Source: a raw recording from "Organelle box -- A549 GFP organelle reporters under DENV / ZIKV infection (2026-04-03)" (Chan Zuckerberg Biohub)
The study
Live A549 human lung adenocarcinoma cells, each well carrying one GFP-tagged organelle marker, are imaged in 3D every 6 h on a spinning-disk confocal, either uninfected (two wells) or infected with Dengue or Zika virus.

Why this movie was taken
It is one of nine fields from well D5 (Zika virus), part of a systematic collection across markers and conditions; it was not chosen for what it shows. Fields of one well may overlap and are not independent replicates. Left: GFP-tagged GOLGA2, a Golgi apparatus marker, as a maximum projection that may not span the full cell depth; gamma 0.7, reduced in size, fixed contrast, brightest parts can saturate. Right: label-free phase of the same field, one plane, reconstructed from brightfield. Four frames at 0, 6, 12 and 18 h after the first; filming began a few hours after virus was added, exact delay and dose not given. Scale 0.352 µm per pixel (each panel about 210 µm wide). No channel reports which cells are infected. No correction for bleaching, drift or focus; cells can move, divide or detach unseen between frames.

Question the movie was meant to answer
Do the distribution and brightness of the Golgi marker, and the shape and number of the cells, change over 18 h in a Zika-infected well, and do they differ from uninfected or Dengue-infected wells?

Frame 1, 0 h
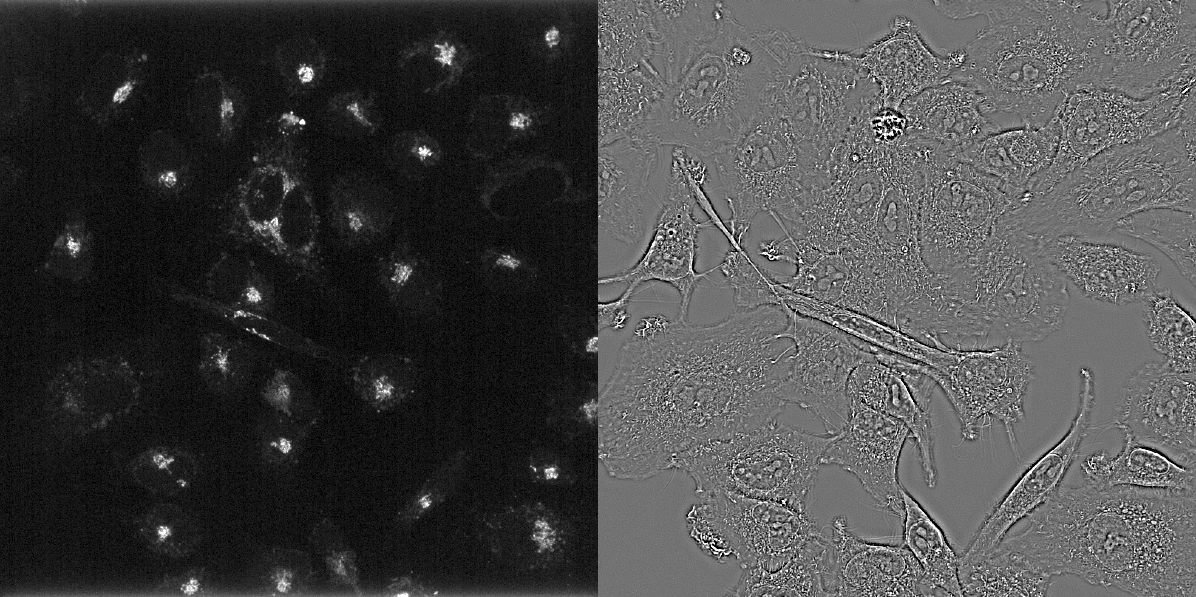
These A549 lung epithelial cells carry GFP-tagged GOLGA2 (GM130), a matrix protein on the cis face of the Golgi, where it helps tether vesicles arriving from the ER and hold stacks together. In interphase, dynein gathers those stacks along microtubules toward the centrosome, forming one ribbon beside the nucleus. Zika virus is known to replicate on ER membranes, bud into the ER and leave through the Golgi, where furin matures its particles. The experiment therefore asks whether infection reorganises this organelle and harms its host cell.

Most cells still keep a normal Golgi: GOLGA2 sits in a compact, knotted patch beside the nucleus, and most cells are flat and well spread, with open gaps between some of them. A few differ. One cell, apparently with two nuclei, has Golgi elements wrapped around both; a very large flat cell holds only faint, scattered puncta; and a thin spindle-shaped cell has its Golgi drawn into strips along both sides of its nucleus. One small, rounded, granular body may be a dying cell. Such variation also occurs in uninfected A549 cultures, through failed division, cell size or shape, so it cannot identify infected cells. Infection is probably early, and this frame serves as the baseline.

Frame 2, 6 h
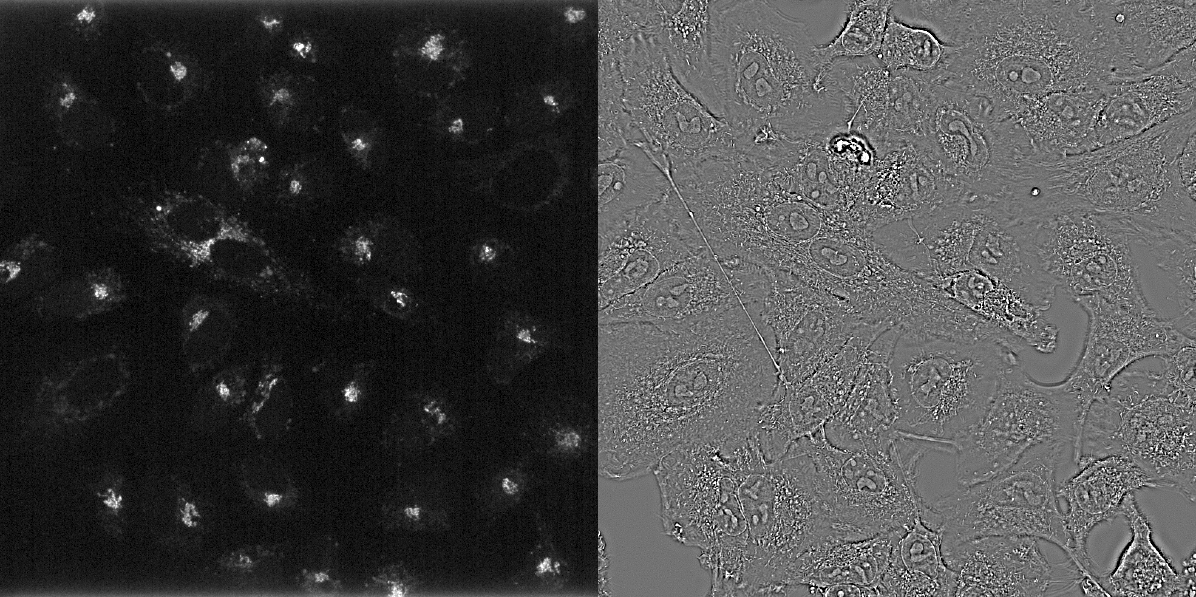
The cells have kept their Golgi assembled while crawling and spreading. In most of them GOLGA2 still forms a compact patch beside the nucleus, suggesting that the dynein transport and stack tethering that maintain it still work. There is no field-wide fragmentation and no obvious cell loss, and the open gaps between cells have shrunk. The patches are only slightly dimmer, no more so than in uninfected wells over the same interval, so bleaching could explain it.

The binucleate cell has stretched out and its Golgi has rearranged: elements that surrounded both nuclei now concentrate in a band between them, with fine puncta still trailing outward. Probably its centrosomes share that space, so microtubules gather stacks there; nothing here requires infection. The large flat cell keeps its faint, dispersed perinuclear elements, so that state is stable.

The long spindle cell is no longer recognisable; it may have shortened or moved. One cell bordering the central gap, apparently flat at 0 h, has drawn in and become granular, yet its Golgi is still compact: either early injury or ordinary retraction during migration. The rounded body has moved a short way, is more refractile, and still carries the bright GFP-positive blobs it had at 0 h. Its failure to respread over 6 h favours a dying cell or remnant over mitosis, but does not reveal why it is dying.

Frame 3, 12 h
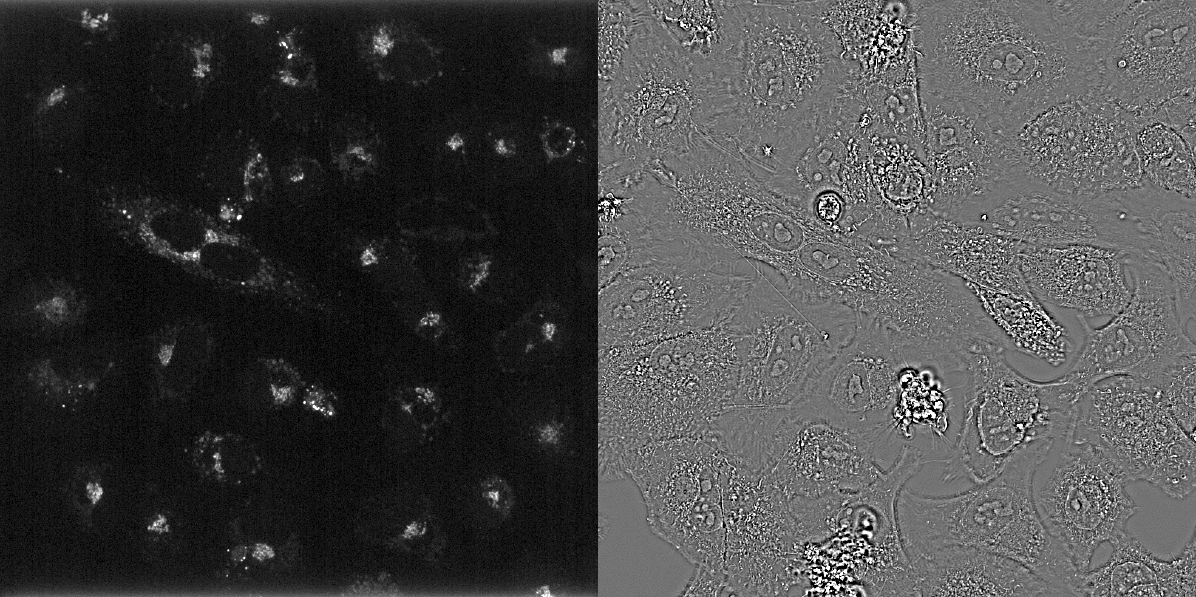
Several cells now appear to be dying while most neighbours keep an assembled Golgi. About five dense bodies are present, against one at 6 h. Three of them, mid-field, at the upper edge and at the lower edge, are cells contracted into blebbed masses, a shape that favours apoptosis-like death over mitosis. The older rounded body has moved to the border of the binucleate cell, still carrying its bright blob.

The mid-field and upper dying cells have their GOLGA2 signal broken into bright, round blobs. In other cells, caspases cut several golgins during apoptosis and the Golgi is dismantled (PMC4635215); that may be happening here, although rounding also stacks signal in the projection and dying cells can autofluoresce.

Some attached cells are also altered. The contracted, granular cell beside the central gap remains shrunken with its Golgi still compact, and two others have drawn in around their nuclei. Below and left of the mid-field dying cell, one keeps only a short Golgi strip with puncta around its nucleus, and another toward the upper right carries a perinuclear ring. These could be early injury, infection, or Golgi rebuilding after an unseen division. Golgi patches in attached cells are also dimmer, the brighter ones by about a quarter since 0 h. In the binucleate cell, Golgi still sits between the nuclei but now also runs along the flank of one of them.

Uninfected fields show almost no such bodies at this time, whereas another Zika field and a Dengue field do, so the deaths probably reflect infection. Which of these cells are infected is unmarked. Virus dose or strain may matter: in one study, wild-type A549 cells survived six days of low-dose Zika (PMC7349056).

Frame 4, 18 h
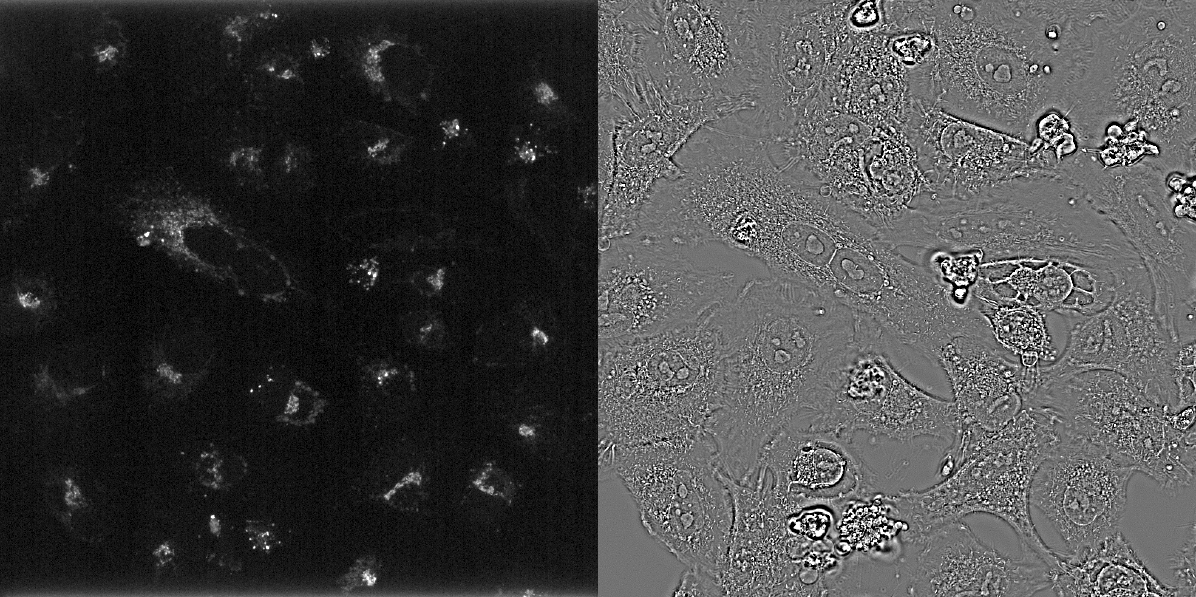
Cell death continues, yet most survivors keep an assembled Golgi. Dense bodies have roughly doubled to about ten, in clusters at the top, right, centre and bottom of the field, and GOLGA2 in several is broken into bright puncta. Beside the central body, one cell has swollen, clear compartments around its nucleus yet retains a juxtanuclear Golgi patch; the cell probably corresponding to it at 12 h was flat and lacked them. Zika causes large ER-derived vacuoles and paraptosis-like death in other human cells, including epithelial cells (PMC11546839), so this may be viral injury; general stress, or retraction leaving spaces between strands, could look similar.

The cell with the short Golgi strip and puncta has apparently contracted around its nucleus, favouring early injury over post-division rebuilding. The granular cell beside the central gap has shortened further and its Golgi has faded, so contraction preceded Golgi loss there. The perinuclear-ring cell may have become a dying body nearby, though six-hour gaps make that identity uncertain.

The binucleate cell's two nuclei now press together; its Golgi has left the space between them and spread at one end, so the internuclear band was transient, perhaps following centrosome movement. A dense body within or over that end carries bright blobs like those of the rounded body seen from the start, so it is probably the same remnant.

Golgi patches in attached cells are dimmer than at 0 h, the brighter ones by about a third, compared with about a fifth in uninfected wells. Golgi fragmentation mainly accompanies death here, and because blebbed bodies are rare in uninfected fields but also appear with Dengue, infection is the likely driver, by a route not specific to Zika.

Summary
GOLGA2 marks the cis-Golgi, whose stacks are normally linked into a ribbon and held near the centrosome by dynein. Zika virus builds its particles in the ER and exports them through this organelle. At 0 and 6 h, most A549 cells kept a compact Golgi beside the nucleus while they crawled and spread, and only one clearly rounded, refractile body stood out; it already carried bright GFP-positive blobs at 0 h. At 12 h, about five dense bodies were present, several of them blebbed, and GOLGA2 in some had broken into bright blobs. At 18 h there were about ten, in clusters, and one cell had large clear compartments around its nucleus. Most attached cells still had a juxtanuclear Golgi, although patches were dimmer and some looser. In the binucleate cell, Golgi elements wrapped both nuclei at 0 h, concentrated between them at 6 h, extended along one nucleus at 12 h, and lay mostly at one end at 18 h, when the nuclei pressed together. The Golgi therefore stayed largely assembled until cells began to die.

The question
Cell shape changes clearly: dense bodies increase from one to about ten, mostly after 6 h. Three uninfected fields from two wells show few or none, while a second Zika field and one Dengue field also gain blebbed bodies by 12–18 h, so the deaths probably reflect infection but are not specific to Zika. Golgi distribution changes mainly in dying and contracted cells; a slight loosening elsewhere is not robust. The brighter Golgi patches dim by about a third here, 41% in the other Zika field and about a third with Dengue, against 20–23% in uninfected fields, so bleaching or other general effects explain part of the dimming and an extra loss from 12 h probably accompanies infection. Attached cells with a visible Golgi go from about 32 to 21–26, while uninfected fields gain cells (about 21 to 27–40); unequal starting crowding, movement across edges and Golgi falling below detection limit that comparison. Fields are few, wells are one or two per condition, and no channel shows which cells were infected. In BHK-21 and Vero cells, Zika expanded the GM130-marked Golgi at 48 h after infection (PMC8648732); most attached cells here show no such strong dispersal, perhaps because filming ended earlier.

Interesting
1. At 18 h, the cell with swollen perinuclear compartments keeps a Golgi patch. ER swelling may precede Golgi collapse, as in Zika-induced paraptosis-like death. Confidence is low, with one cell seen once, and retraction between strands could look alike; a Dengue field also has vacuolated cells at 18 h, so the change need not be Zika-specific. Test with an ER-lumen marker, viral envelope staining and imaging every 10 minutes.
2. The binucleate cell may have engulfed a dying neighbour. A refractile body about 15 µm across with the same bright GFP-positive blob lies near it at 0 and 6 h, at its border at 12 h, and a dense body with similar blobs lies within or over its cytoplasm at 18 h, without the bright halo it had at 12 h. Confidence is low to moderate: identity is plausible but the gaps are long, and the body could lie on top. Test with a membrane label, a pH-sensitive dye and full 3D stacks. Uptake could clear, or possibly spread, infected material.
3. The very large flat cell keeps sparse, faint GOLGA2 at every time point without dying. It may be polyploid, senescent or a low expresser. Uninfected wells contain similarly dim cells, so infection is not needed to explain it. Test with DNA content, a senescence marker and endogenous GM130 staining.

